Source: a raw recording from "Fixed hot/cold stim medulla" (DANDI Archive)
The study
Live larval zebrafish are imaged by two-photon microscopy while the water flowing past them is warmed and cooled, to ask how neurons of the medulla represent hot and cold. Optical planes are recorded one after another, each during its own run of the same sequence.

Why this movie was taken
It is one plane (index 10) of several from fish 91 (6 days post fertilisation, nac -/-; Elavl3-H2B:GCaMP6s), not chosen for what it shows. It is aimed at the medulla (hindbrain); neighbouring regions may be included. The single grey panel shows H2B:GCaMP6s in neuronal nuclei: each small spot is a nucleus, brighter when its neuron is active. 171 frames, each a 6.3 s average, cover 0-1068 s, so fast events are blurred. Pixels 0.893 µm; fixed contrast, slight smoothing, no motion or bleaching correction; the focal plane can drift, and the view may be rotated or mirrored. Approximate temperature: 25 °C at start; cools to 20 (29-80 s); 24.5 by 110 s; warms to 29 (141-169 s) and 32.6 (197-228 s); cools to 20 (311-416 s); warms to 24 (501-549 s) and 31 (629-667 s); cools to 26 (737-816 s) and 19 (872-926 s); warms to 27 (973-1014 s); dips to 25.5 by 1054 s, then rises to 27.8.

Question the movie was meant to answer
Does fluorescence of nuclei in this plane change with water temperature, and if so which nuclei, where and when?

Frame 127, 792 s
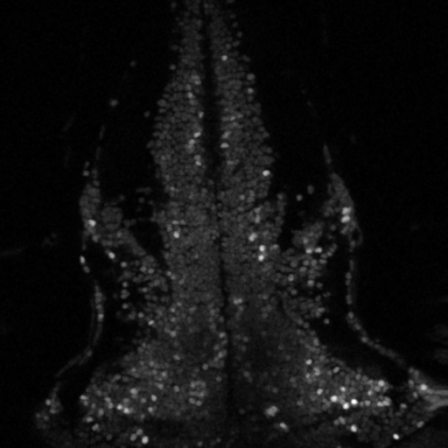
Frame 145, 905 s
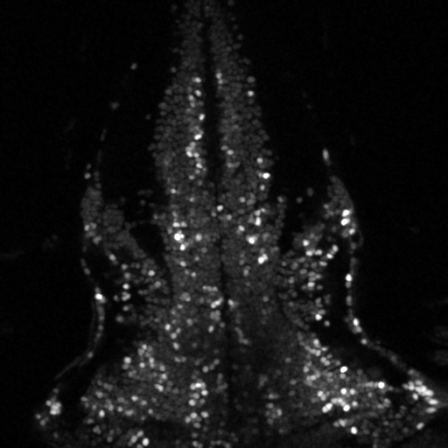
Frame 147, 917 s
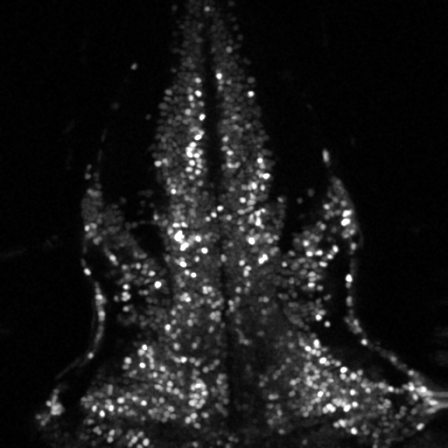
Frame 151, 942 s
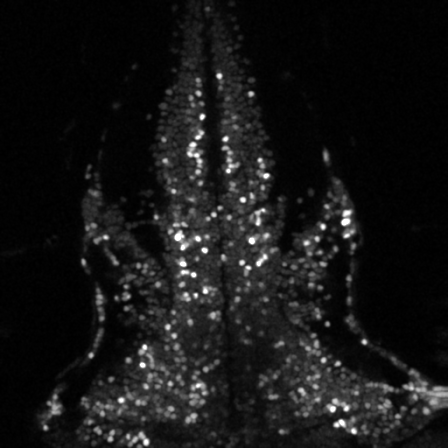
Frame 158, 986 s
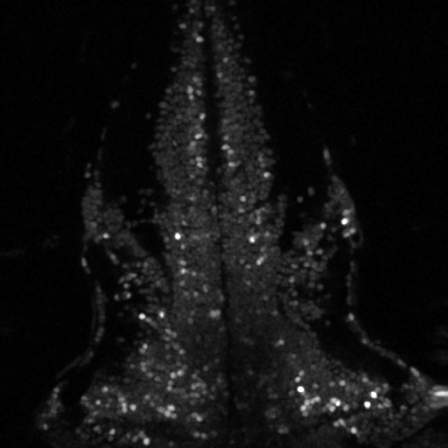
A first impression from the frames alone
Midline cells lead the cold response and fade while the rest is still growing. Seen: at 880 s, about 8 s after the last descent starts, these cells are already bright while most of the wide end is still quiet. They stay bright at 905-911 s and dim at 917 s, when nearly all other cold territories are at their strongest. A similar group is bright at 57 s but not at 88 s. Midline cells on one side are also bright at 396 s and 792 s, but not at 427 s. Inference: these could be phasic cells reporting the onset or rate of cooling, upstream of or parallel to the slower populations. They would be a separate class, not merely the weak edge of the common response.

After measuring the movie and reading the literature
Some hindbrain midline cells respond only during cooling
In one young zebrafish, five of eight measured bright spots beside the hindbrain midline lit up briefly each of the three times the water cooled through about 25 to 20 °C and were nearly dark when it stayed cold or warmed again.

Missing tests come first: no registered neighbouring depths, no behaviour, and no ramps separating speed from temperature. Prediction of the slow descent from the others was uneven (R2 0.72 for R1, 0.33 for the four-spot mean, -1.08 for L1).

The reader's observation is nevertheless there. At 880 s seven midline spots stand at 18-73% of their own peak, while the median of 134 wide-end cold nuclei is at 4%. By 917 s the spots have slipped to 58-76%, the wide end is at 90%, and by frame 150 six of seven are at 8-21%. Of eight spots measured across the run, five repeat this in all three descents to cold and stay at 0.04-0.18 of peak in both cold holds. Three do not: L2 is active at steady 24-25 °C, R2 persists in the cold and answers a warmer descent, and the streak is weak in the slow descent. Seven of eight are brighter in cooling than in re-warming at matched temperature, in three of three pairs.

Focus does shift during the last descent (inactive texture match 0.57 when the cells fade, 0.90 between two bright periods). But the cells are visible at a match of 0.65 and dark at 0.69, and a nucleus 10 px away brightens through the hold. Focus alone is an unlikely cause, not an excluded one.

The interpretation is half right. Five of eight spots behave unlike the common sustained response, but they do not simply report cooling onset. In the slow descent they begin about 50 s late, near 25-26 °C; the fast descents start at about that temperature, so the response looks immediate there. A cooling-only band near 22.5 °C fits the four-spot mean best (0.85), with cold-gated rate close (0.77) and rate alone poor (0.43); the two leading accounts are not separable. Their lead shrinks from the earliest 3-19% of 300 cold nuclei in fast descents to 19-31% in the slow one, and 31 of 300 nuclei are comparably early.

Similar responses occur in five of five other movies (12, 6, 2, 1 and 6 nuclei), mostly away from the midline; fish 62 gives one noisy nucleus, and none reproduces the bilateral motif. Texture failed to support stable focus for 6 of those 27 nuclei.

Cause, mechanism, identity and 'upstream' status are untested. The nearest opened paper describes fly neurons transient to both heating and cooling. What remains possibly new is a cooling-only, mild-cold example in zebrafish hindbrain: a new case of a known kind.

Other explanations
1. Focus change (about 0.08). For: y drift about 1.5 px in the last descent, and focus does shift: texture against frames 140-144 is 0.90 for bright frames 7-10 but 0.64 at frames 147-148, 0.57 at frames 149-152 where the cells fade, 0.58 at frames 70-75, 0.42 at 67-68. Against: the cells are visible at an equally poor match (0.65, frames 61-63) and dark at equal or better ones (0.69 at frames 17-18 and 76-81, 0.64 at 153-156, 0.62 at 158-161); one traced nucleus about 10 px away (314,213) brightens through the hold. Template hits elsewhere: best hold-to-ramp texture match equals or exceeds ramp-to-ramp in 21 of 27; 6 of 27 fail.
2. Rate or onset of cooling alone (about 0.05): rate R2 0.43, 50 s delay in the slow descent. R2 and the streak do respond during warmer cooling, so this is not excluded for them.
3. Weak edge of the common cold response (about 0.05): opposite hold behaviour in 5 of 8 spots.
4. Cold-gated rate or fast adaptation instead of a temperature band (about 0.4 within the main explanation): not separable.
5. Movement or arousal evoked by cooling (about 0.2 as the cause): not testable, no behaviour supplied.
6. Non-neuronal or out-of-plane streak: possible; not relied on.
Raw-data handling: a single plane with no projection; 6.3 s averaging blurs onset and cannot create tens-of-seconds transients differing between neighbours. Fixed contrast saturates few pixels (0.05%). No excerpting of relevance.

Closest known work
Nearest opened: PMC10624821 (passages), Drosophila second-order thermosensory neurons. Same: transient responses to temperature change beside cells tracking absolute temperature; it also reports fly cold receptors with persistent and transient components. Differs: those cells respond to heating and cooling alike and independently of absolute temperature; lateral-horn targets need over 0.2 °C/s. Left as possibly new: a cooling-only, mild-cold-limited example at about 0.1 °C/s in larval zebrafish hindbrain.
PMC5392520 (passages opened), mouse TRPM8 afferents: peripheral cooling detectors; passages did not address adaptation.
PMC10770330 (not opened, abstract), C. elegans avoidance of rapid cooling: different animal and cells.
Zebrafish whole-brain heat studies and mouse spinal temperature-coding studies are recalled as probably closer but could not be opened; leads only.

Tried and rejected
Level-only, rate-only and non-directional band models fit poorly. Re-warming counterpart: 0 nuclei above r 0.75 in 6 of 6 movies. Midline-exclusive class: rejected, 6 of 27 transient nuclei here lie within 20 px of the midline and 3 of 8 template hits. That template was fitted to midline spots of this movie, so its count here is partly circular; the other five movies are not. The time-shift null (0 hits) is an easy one to beat. Unique leaders: rejected, 31 of 300 cold nuclei, including 14 of 134 wide-end ones, are at or above 40% of peak by frame 141. Whole-patch texture including active nuclei was contaminated by activity. Streak onset of 289 s in the slow descent is treated as a false pick. My first draft called the group silent at steady 24-25 °C; L2 contradicts that.

